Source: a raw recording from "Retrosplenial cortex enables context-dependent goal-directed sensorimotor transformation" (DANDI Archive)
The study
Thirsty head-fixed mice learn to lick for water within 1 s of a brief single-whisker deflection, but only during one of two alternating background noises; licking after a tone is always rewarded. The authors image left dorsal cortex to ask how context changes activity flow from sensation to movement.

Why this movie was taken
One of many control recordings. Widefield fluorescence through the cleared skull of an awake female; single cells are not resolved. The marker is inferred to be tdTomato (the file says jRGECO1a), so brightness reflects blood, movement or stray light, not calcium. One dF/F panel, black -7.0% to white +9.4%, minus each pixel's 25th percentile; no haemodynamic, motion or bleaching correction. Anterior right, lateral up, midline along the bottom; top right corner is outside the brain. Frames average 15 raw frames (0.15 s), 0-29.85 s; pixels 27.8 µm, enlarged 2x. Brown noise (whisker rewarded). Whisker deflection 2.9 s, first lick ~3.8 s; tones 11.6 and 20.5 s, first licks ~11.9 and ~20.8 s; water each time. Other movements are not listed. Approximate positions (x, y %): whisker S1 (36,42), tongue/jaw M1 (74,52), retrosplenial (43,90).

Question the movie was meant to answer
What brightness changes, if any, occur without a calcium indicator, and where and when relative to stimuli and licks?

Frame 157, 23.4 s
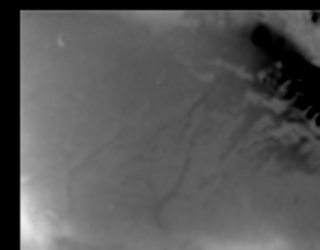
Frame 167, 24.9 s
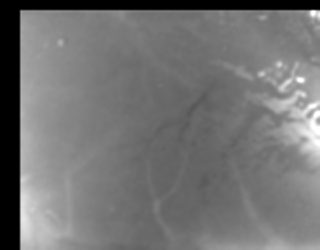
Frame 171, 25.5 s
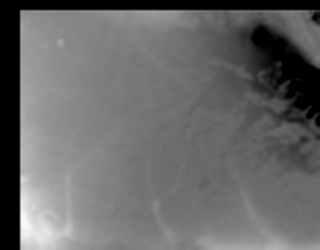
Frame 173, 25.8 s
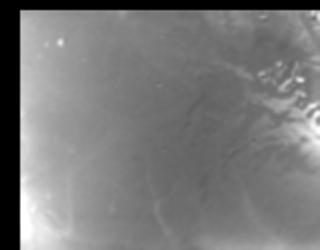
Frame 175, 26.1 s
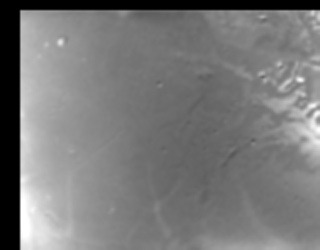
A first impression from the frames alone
Neighbouring vessels take opposite contrast, splitting the tree into artery-like and vein-like parts. Seen: at 23.4 s the medial vessel and long posterior branch are dark. By 24.6-24.9 s the medial stem, posterior branch and anterior branch are bright, while a lateral vessel with branches remains dark. Known: dilated arterioles hold more absorbing haemoglobin, and veins draining active tissue carry less deoxyhaemoglobin, which absorbs red light strongly. Inference: single-channel red fluorescence may separate arterial and venous responses without a vascular label. Simple added light should push dark vessels in the same direction, so it does not readily explain opposite signs. Some bright contrast faded within 0.3 s at 25.8 s, so movement contributes.

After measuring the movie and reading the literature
Neighbouring brain vessels take opposite contrast after movement
In one awake mouse, an artery-like vessel tree on the cortex darkened after each of six task events in two recordings, and in three of the six, neighbouring vessels draining to the midline turned bright about a second later, which fits known blood-flow behaviour of arteries and veins.

Vessel type and blood oxygenation could not be tested: there is no angiogram, raw image or second wavelength. What follows is sign and timing.

The fluorescent protein here does not sense calcium, so surface vessels act as shades over a glowing tissue. The first reader's observation holds. At 23.4 s the lateral tree, medial stem and posterior vessel are all dark. By 24.6 s the stem and posterior vessel are bright (+0.37 and +0.34%) and the lateral tree is darker (-0.69%), with noise of 0.02-0.06%. The lateral tree is darkest at 24.15 s and the midline-draining vessels brightest at 25.35 s.

Across both clips of this mouse the artery-like tree darkened after 6 of 6 events, but veins brightened after it in only 3 of 6. In the others the veins hardly brightened, peaked together with the artery minimum, or peaked 3 s before it. The striking dark-then-bright vein sequence occurred once. Correlations at a lag exceed every circular shift in both clips (r=0.63 at 1.2 s; 0.54 at 0.6 s), yet the first falls to 0.41 without the last event.

Lateral movement is a poor cause. The jump at 26.3 s supplies a control: its pattern explains 99% of frame 177 and at most 12% of any frame from 157 to 171. Vessel profiles have one lobe in the window and two in the jump. Tissue brightness swung by over 2% while both signs held, so added light is also poor. A focus or pressure change may add to the vein signal. Baseline subtraction sets where zero lies but cannot produce the change in sign within 1.2 s; frame averaging of 0.15 s cannot produce the lag.

The same trees reappear in the mouse's other session (map correlation 0.80). Two other control mice show strong vein-like changes with only short dark patches nearby. The full split is thus shown in 1 of 3 control mice.

The best reading is arterial filling with a separate venous change. Identity is inferred from connection to the midline and a crossing. Oxygen washout, as first proposed, is possible but untested: 563 nm light lies near a wavelength where both haemoglobin forms absorb alike, so a bright vein may simply hold less blood. Eyre and colleagues reported exactly such an early fall in midline draining veins in moving mice (PMC11931294). The source paper, in the passages read, does not discuss vessels. What remains new is small: the split is visible in one uncorrected red channel. It is a caution for such data. Two-wavelength reflectance with an intravascular dye would decide.

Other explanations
1. Lateral movement (5% as main cause). Against: projection of all frames 157-171 on the f177 jump pattern gives coefficients -0.007 to 0.038 and R2 at most 0.12, against 1.03 and 0.99 at f177. Vessel profiles have one lobe: weaker/stronger lobe ratio 0.02-0.24 in the window against 0.34-0.79 in the jump, same vessels. For: R2 reaches 0.34 by f175, outside the window; the projection tests one axis; the evenness measure separates poorly (0.997-1.000 against 0.83-0.995), so I do not rely on it.
2. Added light (5%). Against: tissue swung from -1.18 to +1.27 between f164 and f170 while both signs held. For: tissue, corner and displacement terms explain 12-49% of segment variance; residuals keep the sign, but the displacement terms were unreliable.
3. Focus change or pressure on the window (10-15% as contributor). It gives symmetric profiles, and raw images are missing, so it is not excluded for the fast vein-wide signal. It does not readily give opposite signs in vessels that are both dark in the raw image.
4. Less venous blood, not oxygen washout (about 50% as a major part; overlaps the main explanation). For: published fast fall of total haemoglobin in draining veins at movement onset; vein peak 0.4 s after the stimulus in rec_16214290 at 2.9 s. Against: in 3 of 6 events the peak follows the artery minimum by 0.75-1.2 s.
5. Processing. The 25th-percentile subtraction sets the zero, so absolute dark or bright depends on it; it is constant in time and cannot create the sign change within 1.2 s or the different timing. 15-frame averaging (0.15 s) and 0.8 px smoothing cannot create a lag of 0.75 s or more, but hide faster events. The clip's baseline includes the shifted frames after 26.3 s, which can imprint fixed vessel-edge patterns; the window changes against a quiet period avoid this. The clip is one excerpt chosen from a long session.

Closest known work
Nearest: PMC11931294 (Eyre 2025, opened by passages). Awake mice, multi-wavelength reflectance: locomotion gives an early fall in total haemoglobin in large midline draining veins before the rise in whisker artery and vein; principal components help pick vessels. Same: vessel classes of opposite sign around movement, veins at the sagittal sinus. Differs: licking task, one red fluorescence channel, and vein brightening that follows the artery in 3 of 6 events. Left as new: only that the split can be seen in one uncorrected tdTomato channel, in one mouse.
PMC12119086 (opened by passages): GFP haemodynamic occlusion in mouse widefield and two-photon imaging, vessel-shaped fluorescence changes, suspected sagittal sinus role. No artery against vein contrast in the passages read.
PMC9048976 (opened by passages): cat visual cortex arteries dilate; it cites earlier work that veins do not. Different method.
PMC7481125 (not opened, search result only): retrograde dilation of pial arteries in awake mice.

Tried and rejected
Rebuilding raw anatomy from the jump failed (autocorrelation minimum at the search edge, ringing). Dust-dot tracking failed its control: it did not recover the jump at f177, and all its displacements are discarded, including those used as terms in a check. The evenness measure of a check barely separated the jump control and was replaced by the lobe ratio. The right-limb profile lies about 3.5 px off the drawn path, so its a check values are not used. A fixed delayed vein response was tested per event and held in 3 of 6; dark-then-bright veins in 1 of 6.

